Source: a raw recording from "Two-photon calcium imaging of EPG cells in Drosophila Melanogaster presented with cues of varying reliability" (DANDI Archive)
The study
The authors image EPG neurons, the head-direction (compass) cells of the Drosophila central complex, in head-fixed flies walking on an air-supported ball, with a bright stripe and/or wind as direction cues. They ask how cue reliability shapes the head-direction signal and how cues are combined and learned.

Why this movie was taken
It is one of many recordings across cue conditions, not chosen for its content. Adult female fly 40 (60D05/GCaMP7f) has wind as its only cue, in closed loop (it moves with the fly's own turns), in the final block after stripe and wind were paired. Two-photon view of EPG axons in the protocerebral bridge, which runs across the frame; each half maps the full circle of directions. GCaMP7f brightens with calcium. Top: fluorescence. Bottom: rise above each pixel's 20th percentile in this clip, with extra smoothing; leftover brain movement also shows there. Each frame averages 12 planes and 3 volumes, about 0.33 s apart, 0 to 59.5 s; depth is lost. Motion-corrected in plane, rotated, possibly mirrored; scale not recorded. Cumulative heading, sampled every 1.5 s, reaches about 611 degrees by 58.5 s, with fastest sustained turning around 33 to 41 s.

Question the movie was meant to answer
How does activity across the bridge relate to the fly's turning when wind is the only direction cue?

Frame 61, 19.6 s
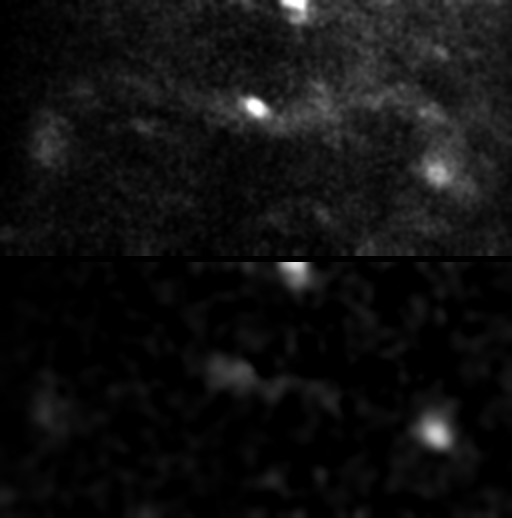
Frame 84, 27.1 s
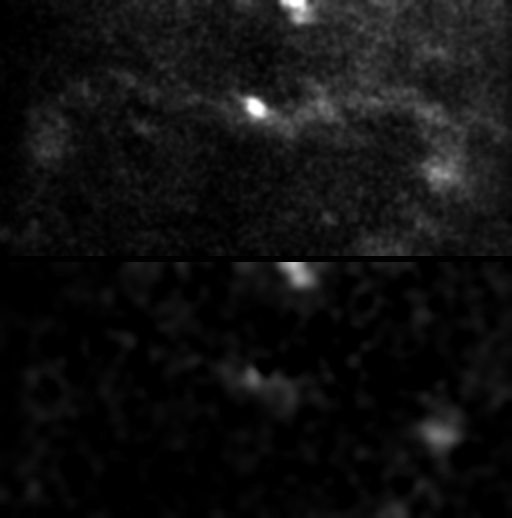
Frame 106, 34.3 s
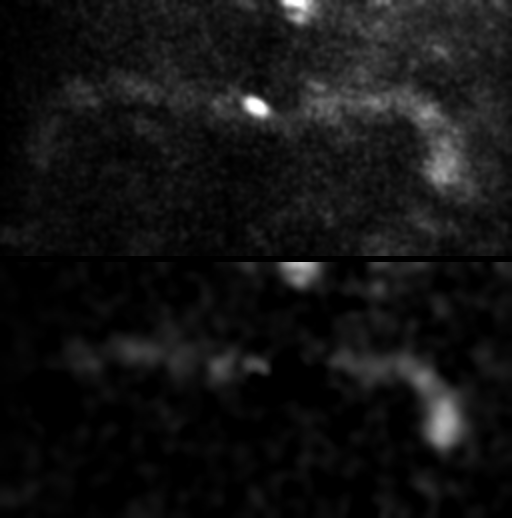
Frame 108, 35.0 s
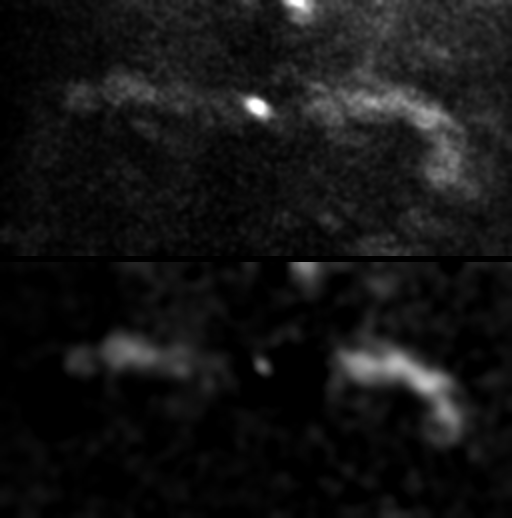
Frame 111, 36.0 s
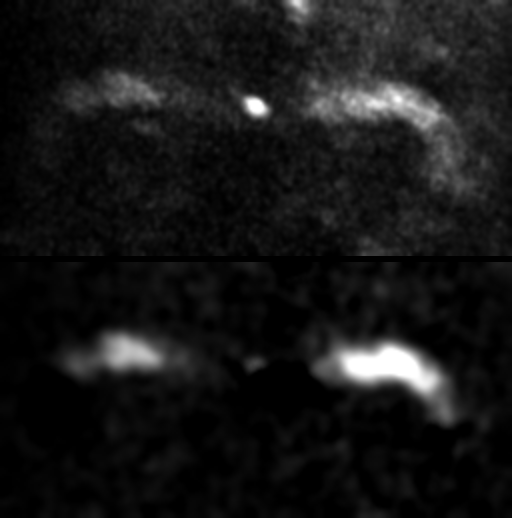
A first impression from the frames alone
The bump leaves its resting sector at nearly the same heading on two successive turns, which suggests a repeatable distorted heading map rather than random stalls. Seen: the bump departs twice from the same place and in the same way. GCaMP7f first spreads thinly along the bridge (34.0-34.3 s and 58.8 s), then the bend and mid-bridge light up as the outer limb fades (35.0 s and 59.5 s). By the heading values in the notes, the fly had turned about 245-255 degrees at the first departure and about 611 degrees at 58.5 s, which is 251 degrees plus one full turn. The stalls also overlap in heading: roughly 80-225 degrees on the first lap and 150-250 on the second. Turning of about 20 degrees per second moves the bump at 0-1.5 s but not at 49.5-54.6 s, so weak turning drive alone is a poor explanation. Inference: with wind as the only cue, a broad range of headings may collapse onto one sector of the compass and the rest be stretched, for example if wind input to ring neurons distinguishes some directions poorly or was learned unevenly during pairing. This would weaken the readings in Notes 9 and 18 that wind is not anchoring the bump. Only two departures are available, heading is coarse, and the first also coincides with the start of the fast turn.

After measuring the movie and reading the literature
Fly compass sticks, then leaves at matching headings
In one fly guided only by wind, the compass signal stayed put through about 100 degrees of turning on 2 of 2 laps and left at nearly the same heading both times, but the rest of the lap did not repeat and the role of the wind is untested.

What could not be tested comes first. These clips have no wind-off control and no absolute wind direction, so a role for wind is inference. The one direct test of a repeatable map came out against it.

Seen. EPG compass neurons hold a bump of activity that should move one-for-one with the fly's turns. On 2 of 2 laps it sat across the end of the map while this fly turned about 95 degrees (19.5-33 s) and almost 120 degrees (49.5-58.4 s), with slopes near zero. Small shifts within the sector did occur. Both departures look alike, at heading 252-261 and with a last recorded heading of 251 modulo 360. The match is good to about 20 degrees and would arise by chance about one time in ten.

Could processing produce it? A simulated gain-1 bump with the bridge's measured baseline and noise was recovered with slopes above 1, so dimness alone does not. Averaging 12 planes could still hide movement between stacked units, which the simulation does not model. The clip was picked for much turning and ends during the second departure.

Against a repeatable map. At headings 0-105, lap 2 trails lap 1 by 35 to 156 degrees, and the bump nearly stalls in a different, bright sector during the fastest turn. Lap 1's curve predicts lap 2 worse than a gain-1 line, in 2 of 2 clips of this fly. In the earlier block 3 of 5 fast moves start at 103-141 degrees, but choosing three of five makes that unremarkable.

For some outside reference. The bump catches up after the first stall. Once it fades from mid-bridge and reappears in the resting sector with little turning. By my arithmetic on checks, 7 of 10 fast moves in three movies clearly shrink the error from a gain-1 line, 1 hardly changes it and 2 enlarge it; no null was run. A backward drift in the earlier block is not clearly a correction.

Inferred. A sticky bump that catches up in quick moves, perhaps guided by wind, is the best reading (about 45%). A fixed warped map (20%) and failed slow-turn integration without anchoring (20%) remain; turning in the first stall never exceeded 17 deg/s.

Print. Noorman et al. looked for stalls and uneven gain in darkness and found no apparent signatures in several flies. A ring model predicts slow-turn stalls. The source paper pools offset variance and, in the passages read, does not plot phase against heading. What is left as new is one wind-only fly with matching departures on two laps.

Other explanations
A. Repeatable distorted wind-to-compass map (the reader's reading), about 20%.
For: 2 of 2 departures match here; 3 departures within 38 degrees in the earlier block; forward passes there share a plateau near phase 100-130 at headings 30-100.
Against: those 3 were picked from 5 fast moves. The 3.3% chance figure is for three moves chosen in advance; with ten possible triples it is not significant (inference). Entry does not repeat: at headings 0-105 lap 2 trails lap 1 by 35 to 156 degrees, and at 38-106 degrees its pattern best matches lap 1 at headings 0-20 (r 0.96-0.98). Lap 1's curve predicts lap 2 worse (mean cosine 0.28) than a gain-1 line fitted to lap 1 (0.45). In the earlier block: 0.62 against 0.65 before the reversal, 0.41 against 0.72 for the whole clip. Residuals match no better at zero shift than at most shifts, in 2 of 2 clips.

B. Failed integration of slow turns with no anchoring, about 20%.
For: turning in the first stall never exceeds 17 deg/s and the first departure coincides with the fast turn.
Against: stalls at 17-24 deg/s here and at 18-43 deg/s in the earlier block; relocation with little turning.

C. Projection or imaging hides real movement at the end of the map, about 10%.
For: the sector is dim, bends downward, holds a saturated speck, and 12 planes are averaged, so units stacked in depth would merge. The simulation used projected intensities and does not model stacking.
Against: gain 1 is recovered in simulation; plateaus in the same fly's earlier block lie elsewhere, at phases of about 100-150 and 300.

D. Motion or decoding artefact, about 5%. Both halves change in register. The dF/F and range decoders disagree with the z-score decoder in some windows (43-49.5 s here, the range decoder in the earlier block, dF/F in fly 41).

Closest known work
NEAREST: PMC11537979 (opened; Noorman et al. 2024). Same question: do fly compass bumps stall or move unevenly? It names drift to stereotyped positions, failed slow turns and orientation-dependent gain as signs of a discrete network, and reports no apparent signatures of these in several flies in darkness. Differs: darkness, ellipsoid body, best-performing flies. Left as new: one wind-only fly with two long stalls and two matching departures.

PMC9286743 (opened). Model fails to move the bump below about 30 deg/s, wider with uneven weights, and cites Seelig and Jayaraman 2015 for impaired integration of small velocities in flies. Same: stalls in slow turns; most stall turning here is within its range. Differs: some turning in the earlier block reached 43 deg/s.

PMC12321575 (opened; source). Wind cue, variable offsets; pooled variance only.

PMC5440168 (opened). Bump tracks heading in darkness with drift and larger slow shifts; no wind.

PMC13450861 (opened). Attractor model citing the source; the searched passages gave nothing on warped maps.

PMC7507644 (tried from memory as the fly wind-compass paper; not in the open collection). Uneven wind coding in ring neurons is a lead only.

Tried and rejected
Hidden movement in the dim sector: made unlikely by the gain-1 simulation, which does not model depth stacking. A single fixed sticking place: plateaus differ in the same fly's earlier block. Heading clock lag: velocity cross-correlation peaks at zero frames in three movies, weakly (0.25, 0.36, 0.50). Map repeat: lap 1's curve does not beat a gain-1 line. The period that maximised cross-half correlation (276-296 px) was replaced by the block-boundary period (258-270 px); stall slopes stayed flat for 245-275 px. Fly 41: the z-score decoder gives slopes near 1 in three of five windows, dF/F fails, so it is not used as evidence beyond the fast-move count. Not run: null for error-shrinking moves, darkness or stripe comparison, raw planes. Searches for wind-direction coding and sticking bumps found no direct match.

